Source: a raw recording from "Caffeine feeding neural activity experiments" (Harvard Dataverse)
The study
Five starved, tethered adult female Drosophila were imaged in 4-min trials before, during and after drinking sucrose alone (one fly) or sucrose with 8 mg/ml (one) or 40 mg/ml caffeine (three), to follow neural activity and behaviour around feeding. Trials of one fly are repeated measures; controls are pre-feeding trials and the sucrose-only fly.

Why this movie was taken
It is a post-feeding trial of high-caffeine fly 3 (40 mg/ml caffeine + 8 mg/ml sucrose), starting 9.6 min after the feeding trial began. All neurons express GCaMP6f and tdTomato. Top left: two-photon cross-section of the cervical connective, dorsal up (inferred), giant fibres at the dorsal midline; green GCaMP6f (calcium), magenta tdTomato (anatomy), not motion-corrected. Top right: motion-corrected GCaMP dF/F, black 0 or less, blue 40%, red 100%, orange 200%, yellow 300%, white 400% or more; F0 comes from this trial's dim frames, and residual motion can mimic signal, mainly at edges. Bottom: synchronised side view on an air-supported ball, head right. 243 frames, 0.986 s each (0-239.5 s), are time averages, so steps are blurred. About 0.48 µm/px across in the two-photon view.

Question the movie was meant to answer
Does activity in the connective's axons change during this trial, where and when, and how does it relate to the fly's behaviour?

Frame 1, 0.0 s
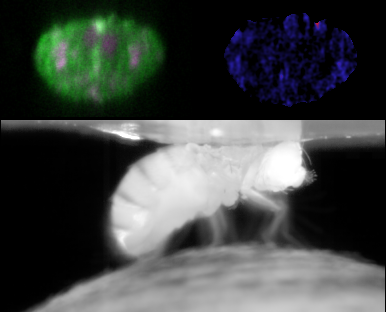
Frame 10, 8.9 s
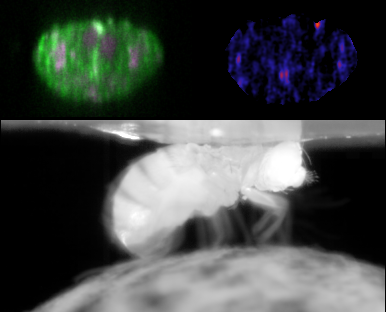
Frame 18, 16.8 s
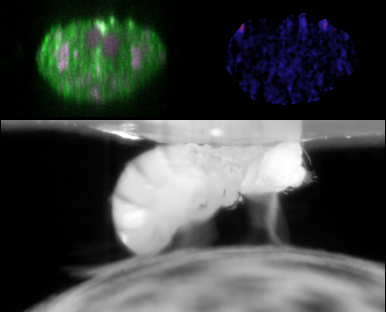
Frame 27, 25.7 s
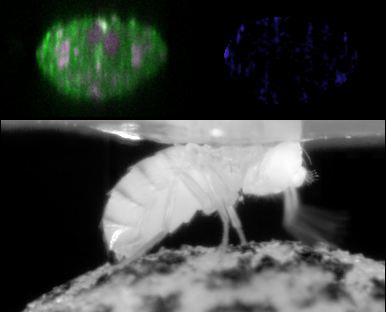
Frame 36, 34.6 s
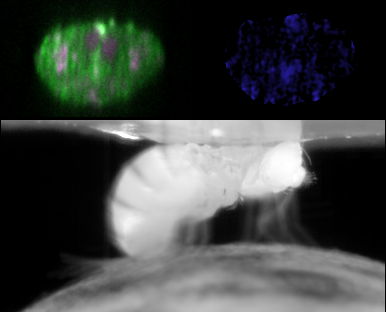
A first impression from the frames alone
Ventral and flank axons switch on for only some walking, so they probably carry gait or limb load rather than walking itself. Seen: the ventral focus and flanks brighten together during some leg movement (8.9, 95.0, 129.6, 143.5, 170.2, 204.9, 211.8 s) and are dark in pauses with forelegs sweeping (12.9, 25.7, 61.4, 191.0 s). They are also weak or absent in clear movement (40.6, 108.9, 184.1 s). Many of the bright seconds show the front femurs folded up under the head. Inference: the axons encode a gait, walking direction or leg loading, or an ascending report of these. Known: the connective carries both descending and ascending axons, and pan-neuronal labelling cannot separate them.

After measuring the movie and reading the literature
Neck-nerve walking signals drop out during some ball movement
In one trial of one caffeine-fed fly, a set of nerve fibres in the neck that is usually bright while the fly moves its ball went dark in about 19 of 187 moving seconds, more often with the hind legs trailing; why is not known.

What is missing comes first. Gait, load, walking direction and step phase cannot be tested: frames are one-second averages and the ball was not tracked. No pre-feeding trial of this fly was available.

The connective carries commands down to the legs and reports of movement up to the brain. A ventral near-midline focus and both flanks do brighten together during some leg movement: left-right r=0.93, ventral-flank about 0.8, and 14 of 14 named moments behave as stated. GCaMP rises 37-48% between lower and upper quartiles while tdTomato rises 1-6%. Sliding tissue therefore does not explain the main change, though the connective shifts sideways with it and some flank signal may be motion. The authors' registration, the cross-section view and my rigid correction cannot fully exclude that.

Similar axons are bright in movement and mostly silent at rest in 4 of 5 other movies, from three flies including sucrose-only; the fifth fly's ball was still. The basic pattern does not need caffeine.

The dropout is narrower. Of 187 moving frames 22 were dark; three were mis-scored pauses, leaving about 19 in 12 epochs, mostly single seconds. Mixed start-stop seconds could produce such frames, so I kept only those at least three frames from stillness: 15 of 136 here against 2 of 255 in the other four walking movies. With the loosest ball rule the low-caffeine fly reaches 9 of 104, so the contrast is a matter of degree. It rests on one trial of one fly.

Leg images predict about half to two thirds of the signal within movement; blur, a crude speed proxy, predicts nothing. Hind legs trail in 16 of 19 dark frames against 20 of 72 bright ones. Yet 11 of 47 strongly trailing frames are bright, the hind-leg link fails in three other flies, and once displacement is removed leg images predict R2 of only -0.02 to 0.11, or 0.26-0.30 if it is removed from both sides. Posture is thus a correlate in this trial and not a demonstrated cause. The folded front femur is not supported. The foci also split in 15 moving frames, so several cell types are likely (inference). Turning stays open, since streak angle differs.

The source paper says connective activity accompanies walking. The nearest opened study, PMC10076225, already shows ascending axons tied to walking, turning or pushing. Published ventral-medial and lateral descending pairs encode head grooming, which fits poorly with darkness in the foreleg-sweeping pauses. What is left as new is the layout and this one trial's dropout: a modest new case of a known kind.

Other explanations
1. Turning or walking direction (about 25%). For: streaks at the left of the ball are steeper when the axons are on (median -18.5 vs -14.6 deg); partial rho -0.39 flank, -0.18 ventral. Against: streak direction predicts only R2 0.18 flank and 0.03 ventral; flanks stay at r=0.93 with each other, unlike one-sided steering. Sign unknown, ball not tracked.
2. Residual motion or tissue displacement (about 10% for the whole effect, likely some share in the flanks). For: dx rho 0.73; displacement R2 0.51; flank tdTomato rises up to x1.26 in other flies. Against: tdTomato x1.01-1.06 here; mid-leg link keeps its sign in 4 of 4 displacement bins, though weak for ventral (0.11-0.44).
3. Mixed or mis-scored seconds (about 5%). 1-s averages and GCaMP delay could make start or stop seconds look dark; 3 of 22 were indeed mis-scored. Against: 15 dark frames lie at least 3 frames from stillness.
4. Foreleg or head-directed axons, like the medial-ventral and lateral head-grooming descending pairs in PMC9605690 (under 5%). For: layout. Against: dark in the 4 listed foreleg-sweeping pauses.
5. Simple speed coding (under 5%): blur R2 about zero, but blur saturates.
6. Caffeine: cannot tell; one trial, and high-caffeine fly 2 has 0 of 71.

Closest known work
Nearest: PMC10076225 (Chen 2023; opened): ascending neurons mostly encode walking; a simple walking regressor suffices for some and not others (e.g. turn ANs); single-leg movements do not explain activity; MANs encode pushing and backward walking. Same: bilateral axons active in only part of movement. Left as new here: only the layout (ventral plus both flanks) and its dropout in one trial.
PMC9605690 (Aymanns 2022; opened): descending populations; most encode walking, turning more than speed, joint angles add very little. Differs: walk axons are dorsal; prominent ventral-medial and lateral pairs encode head grooming.
PMC6197219 (Chen 2018; opened): dMANs fire with six-leg pushes on the ball (left-right r=0.96), MDNs with backward walking (0.93), DNa01 with turning, DNb06 only partly with locomotion. Differs: identified cells.
PMC12778575 (opened): steering descending neurons tied to specific limb gestures. Differs: unilateral steering.
PMC9411199 (source; opened): walking-associated activity only.

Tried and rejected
Front femur folded under the head: no stable link after correction, though single uncorrected pixels reach 0.53-0.63. Ball blur as speed: no prediction within movement. Dark seconds as a ball coasting under still legs: leg sharpness equals other moving frames (29.5 vs median 30.4; pauses 39.0). Hind-leg rule in other flies: not repeated. Hind legs trailing as a sufficient cause: rejected by 11 of 47 bright frames. Three of my own dark frames removed on inspection. Walking direction from successive frames: not attempted, ball likely moves too far in 1 s.

